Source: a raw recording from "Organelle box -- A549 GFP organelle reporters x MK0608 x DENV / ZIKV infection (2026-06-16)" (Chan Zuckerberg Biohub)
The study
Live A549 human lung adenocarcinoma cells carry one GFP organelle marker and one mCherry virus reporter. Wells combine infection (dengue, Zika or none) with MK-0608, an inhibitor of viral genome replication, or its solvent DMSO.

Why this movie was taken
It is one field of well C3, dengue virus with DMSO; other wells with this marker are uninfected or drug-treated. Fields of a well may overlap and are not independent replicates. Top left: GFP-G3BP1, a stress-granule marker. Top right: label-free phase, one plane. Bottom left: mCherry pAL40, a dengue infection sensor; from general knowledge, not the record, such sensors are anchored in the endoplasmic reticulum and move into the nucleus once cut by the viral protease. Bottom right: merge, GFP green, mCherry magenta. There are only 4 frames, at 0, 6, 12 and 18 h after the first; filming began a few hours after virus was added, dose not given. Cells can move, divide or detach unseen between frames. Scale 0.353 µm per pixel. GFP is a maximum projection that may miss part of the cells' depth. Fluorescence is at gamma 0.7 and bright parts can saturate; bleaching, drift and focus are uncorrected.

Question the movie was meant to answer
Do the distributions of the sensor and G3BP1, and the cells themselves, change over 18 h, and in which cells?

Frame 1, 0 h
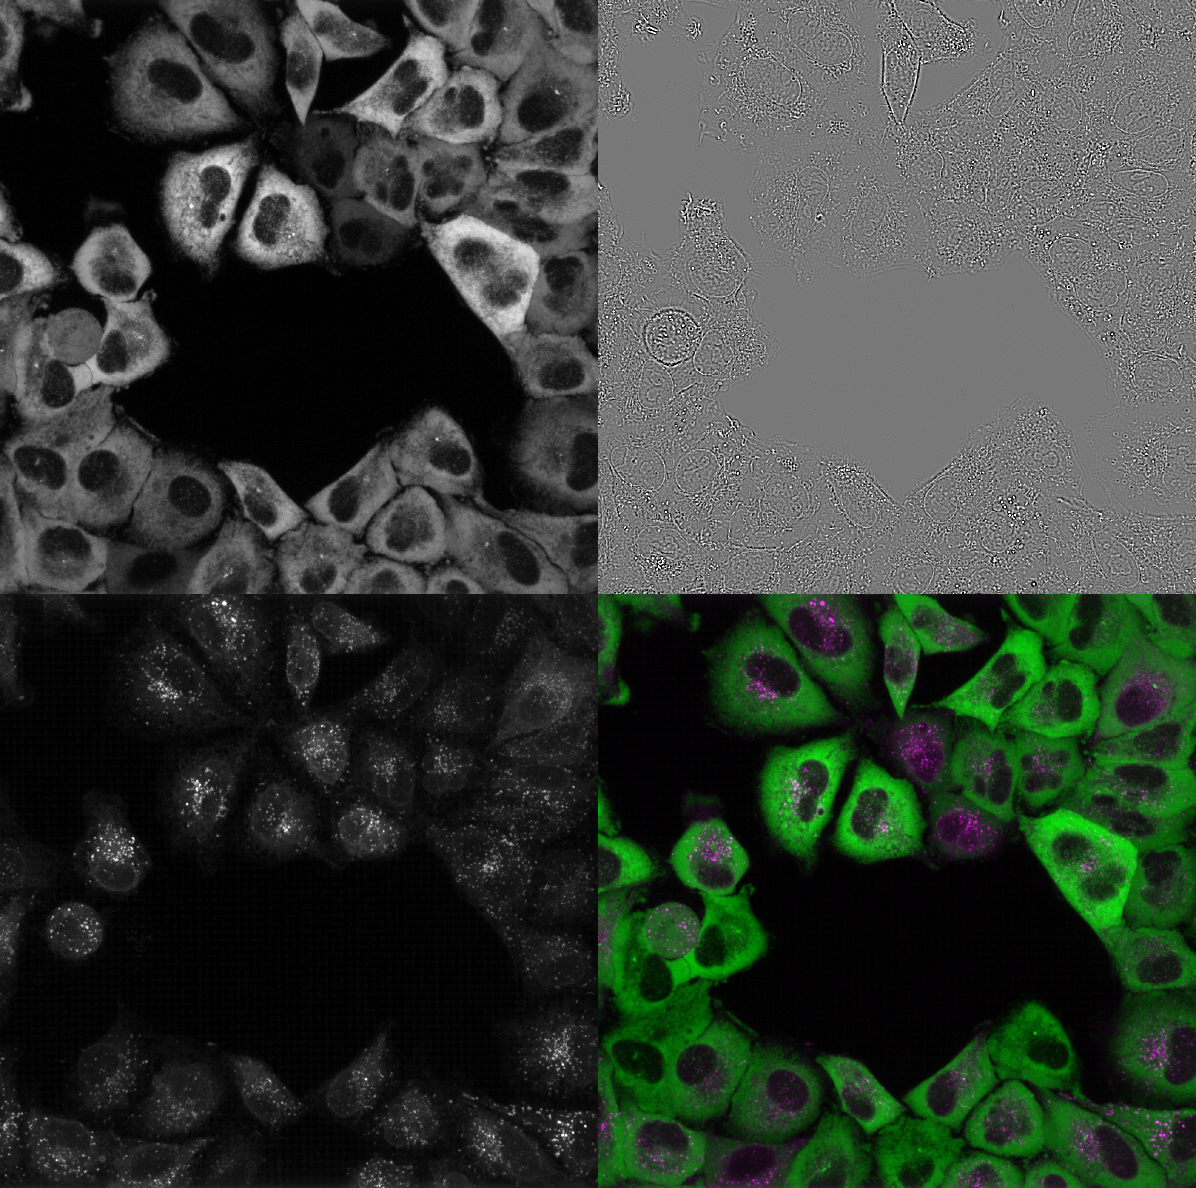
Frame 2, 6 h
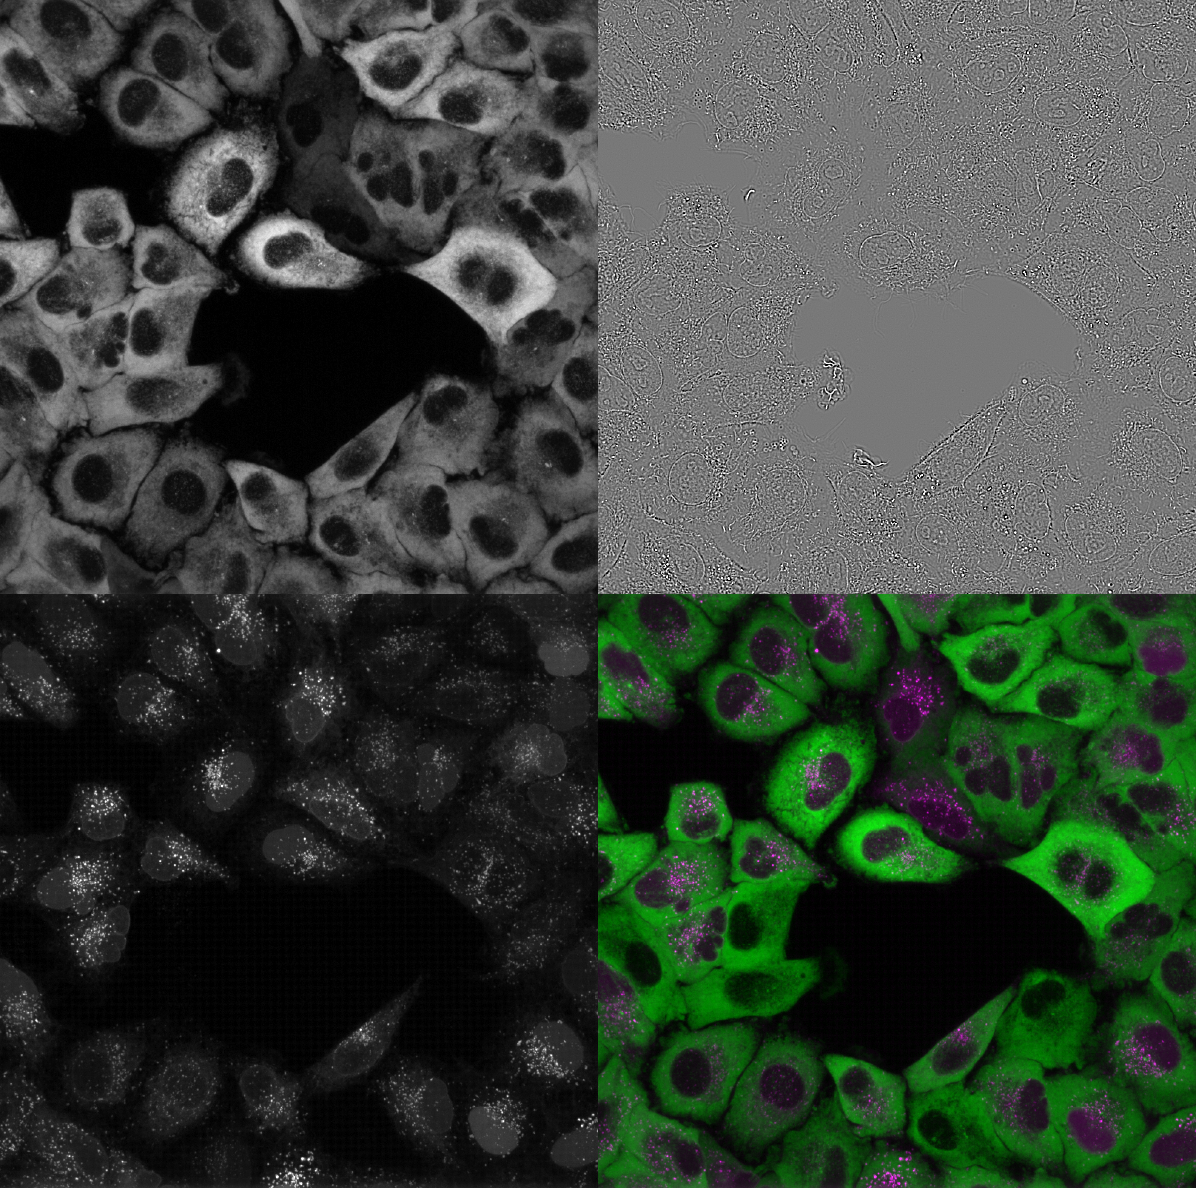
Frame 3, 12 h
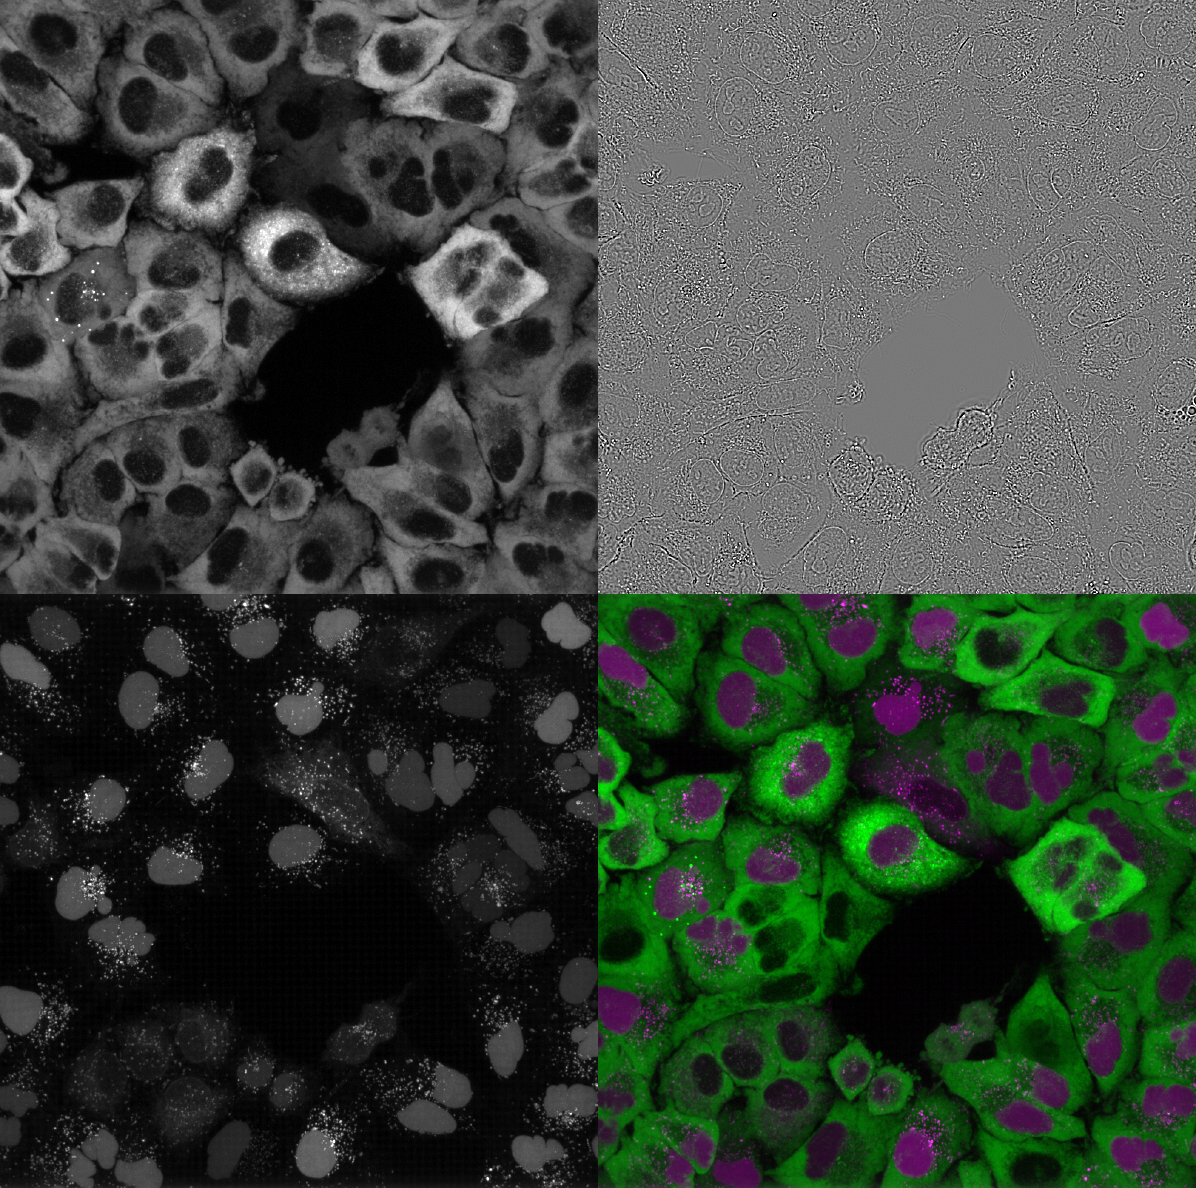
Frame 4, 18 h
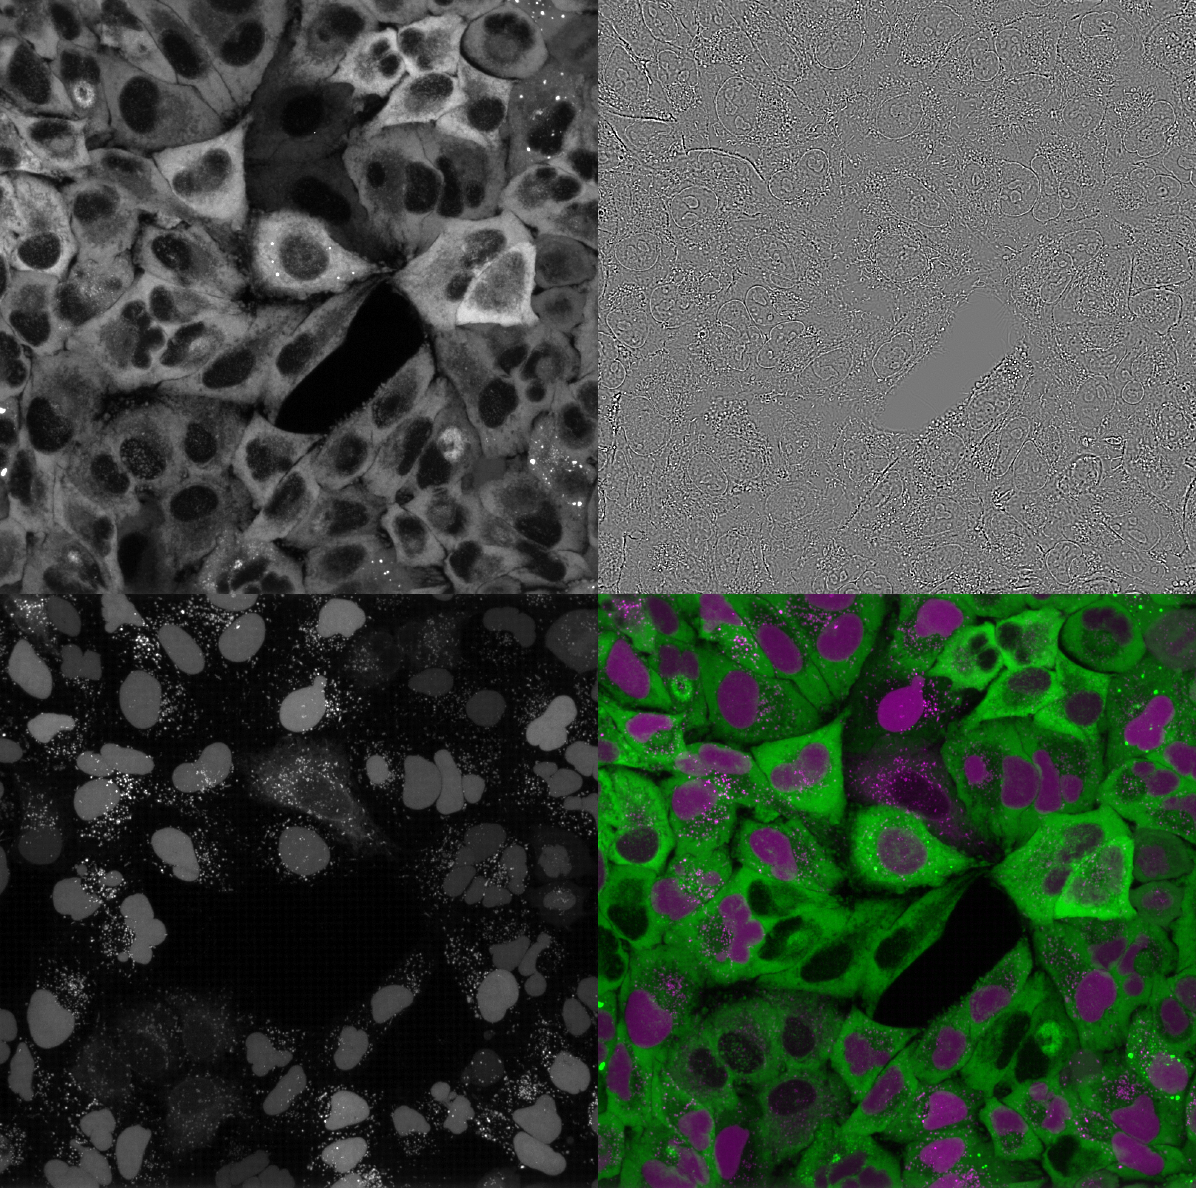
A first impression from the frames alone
A dividing cluster keeps its sensor in the cytoplasm while its neighbours respond. Two neighbours with visible cytoplasmic sensor at 6 h occupy a place that holds four nuclei at 12 h, and these nuclei still exclude sensor at 18 h, although infected-looking cells lie beside them. They make the reporter, so the negative is informative. Apparent division without nuclear sensor also suggests that mitosis alone does not trap sensor in nuclei. Heritable low permissiveness, antiviral signalling between sisters, or simple escape from virus could each explain it. Kinship is inferred across 6 h gaps.

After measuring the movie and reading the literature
Four neighbouring cells show no dengue sensor signal
In one dengue-treated field where the infection sensor entered nearly every nucleus by 18 hours, two neighbouring cells apparently became four and none of the four showed the signal, most simply because the two were not infected or were running late.

What cannot be tested comes first: no viral antigen, no interferon marker, no lineage between 6 h frames and no frame after 18 h. The cause is therefore inference.

In this dengue-treated field the sensor moves into most nuclei. The median nucleus-to-ring ratio rises from 0.84 to 9.8 over 18 h, against 0.64 at 18 h in an uninfected field. At the lower left, two adjoining cells at 6 h are replaced by four nuclei at 12 h, seen in three channels, with areas falling from about 210 to 105-139 µm2. At 18 h, 4 of 4 have ratios of 0.75-1.31 and a flat nuclear level. The observation is real; 'exclude' is too strong, because the values sit in the upper uninfected range and weak translocation is not ruled out. Sensor level is ordinary.

Projection could blur ER over a nucleus and push the ratio towards one, but would not hide the strong nuclear signal seen in neighbours of the same frame. Six-hour sampling, however, makes kinship an inference.

Division does not protect: a cell touching the island also became two, and 2 of 2 products became strongly positive.

Counted as cells, the main field's 7 negatives among 52 objects cluster (6 contacts, 1.46 expected, p 0.003). But kin are not independent. Counted as four founders among 40 hand-listed 6 h nuclei, one adjacent pair or more arises in 41% of draws. No such island occurs in three other fields, which hold 2 clear negatives among 130 objects.

Delay is common: in those fields 10 of 12 cells lacking nuclear signal at 12 h were matched to positive cells at 18 h, including an apparent sister pair. Against this reading, only 1 of 7 such cells converted in the main field. That leaves room for stable non-infection, or for low permissiveness, in this field.

I favour two founders that were uninfected or delayed and then divided (about 65%, not separable). Shared low permissiveness (18%), a faulty sensor (8%) and local protection (5%) remain. The first reader's list of causes is reasonable, but one island cannot choose among them.

The nearest paper opened, PMC9640912, describes the same sensor principle and cell-level timing in dengue. Infection variability is reviewed in PMC8402812, and heritable susceptibility is known for Listeria in PMC13307960. What is left is one unreplicated island of four cells, not found described within limited searches; the record has no paper.

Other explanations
Inherited or local low permissiveness of two founders: about 18%. For: all 4 products negative; an apparent top pair also negative (2 of 2); low conversion in this field (1 of 7). Against: one island in four fields; chance adjacency 41%; concordance of sisters is expected from a shared founder infection state.
Interferon or local protection: about 5%. For: grouping. Against: positive cells touch the island, including both products of a dividing neighbour; no marker.
Infected cells with a defective sensor: about 8%. For: two bright cells stay negative (spindle 0.8, C3_2 bright 0.69 at 18 h). Against: ordinary sensor level and two founders needed. Untested without antigen.
Artefact or migrants mistaken for division: about 4%. Focus, bleaching and saturation do not explain it, as neighbours brighten in the same frames; migration in a 6 h gap is not strictly excluded.

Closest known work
Nearest: PMC9640912 (opened in passages). ER-anchored NLS reporter cut by flavivirus protease; nuclear signal from about 8 h in DENV-infected U2OS cells, none in mock, per-cell half-maximum times. Same sensor principle; different cells; passages read do not treat sisters, division or negative islands.
PMC8402812 (opened in passages): review of cell-to-cell infection variability including dengue and Zika and heritable causes; same phenomenon, no live lineage in passages read.
PMC13307960 (opened in passages): heritable macrophage states set clonal susceptibility to Listeria; same idea, bacteria. It cites a skin viral-resistance lineage preprint not opened.
PMC5676043 (abstract only): HSV-1 success linked to cell-cycle proteins.
Left as new: one island of four dengue-sensor-negative cells, kinship inferred.

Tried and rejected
Automatic GFP-hole segmentation also caught gaps between cells; its negative counts and clustering p values (0.017, 0.34, 0.04, 0.15) were discarded. First ring masks included one bad value (ratio 1.98, solidity 0.83), and gave 0 h ratios of 1.45 and 1.11 where discs gave about 0.9. Two C3_2 cells first curated as negative have ratios 5.3 and 5.8 and were reclassified; the C3_2 clustering value in a check is therefore void. A 75 px neighbour cutoff does not join the founders themselves, so its chance values (3-15%) were not used; the result depends on cutoff. Low sensor expression was tested and rejected. Hand curation and frame-to-frame matching were not blinded; one C3_2 late cell was mitotic at 12 h, so its ratio is not nuclear. Searches ran out before the skin preprint.

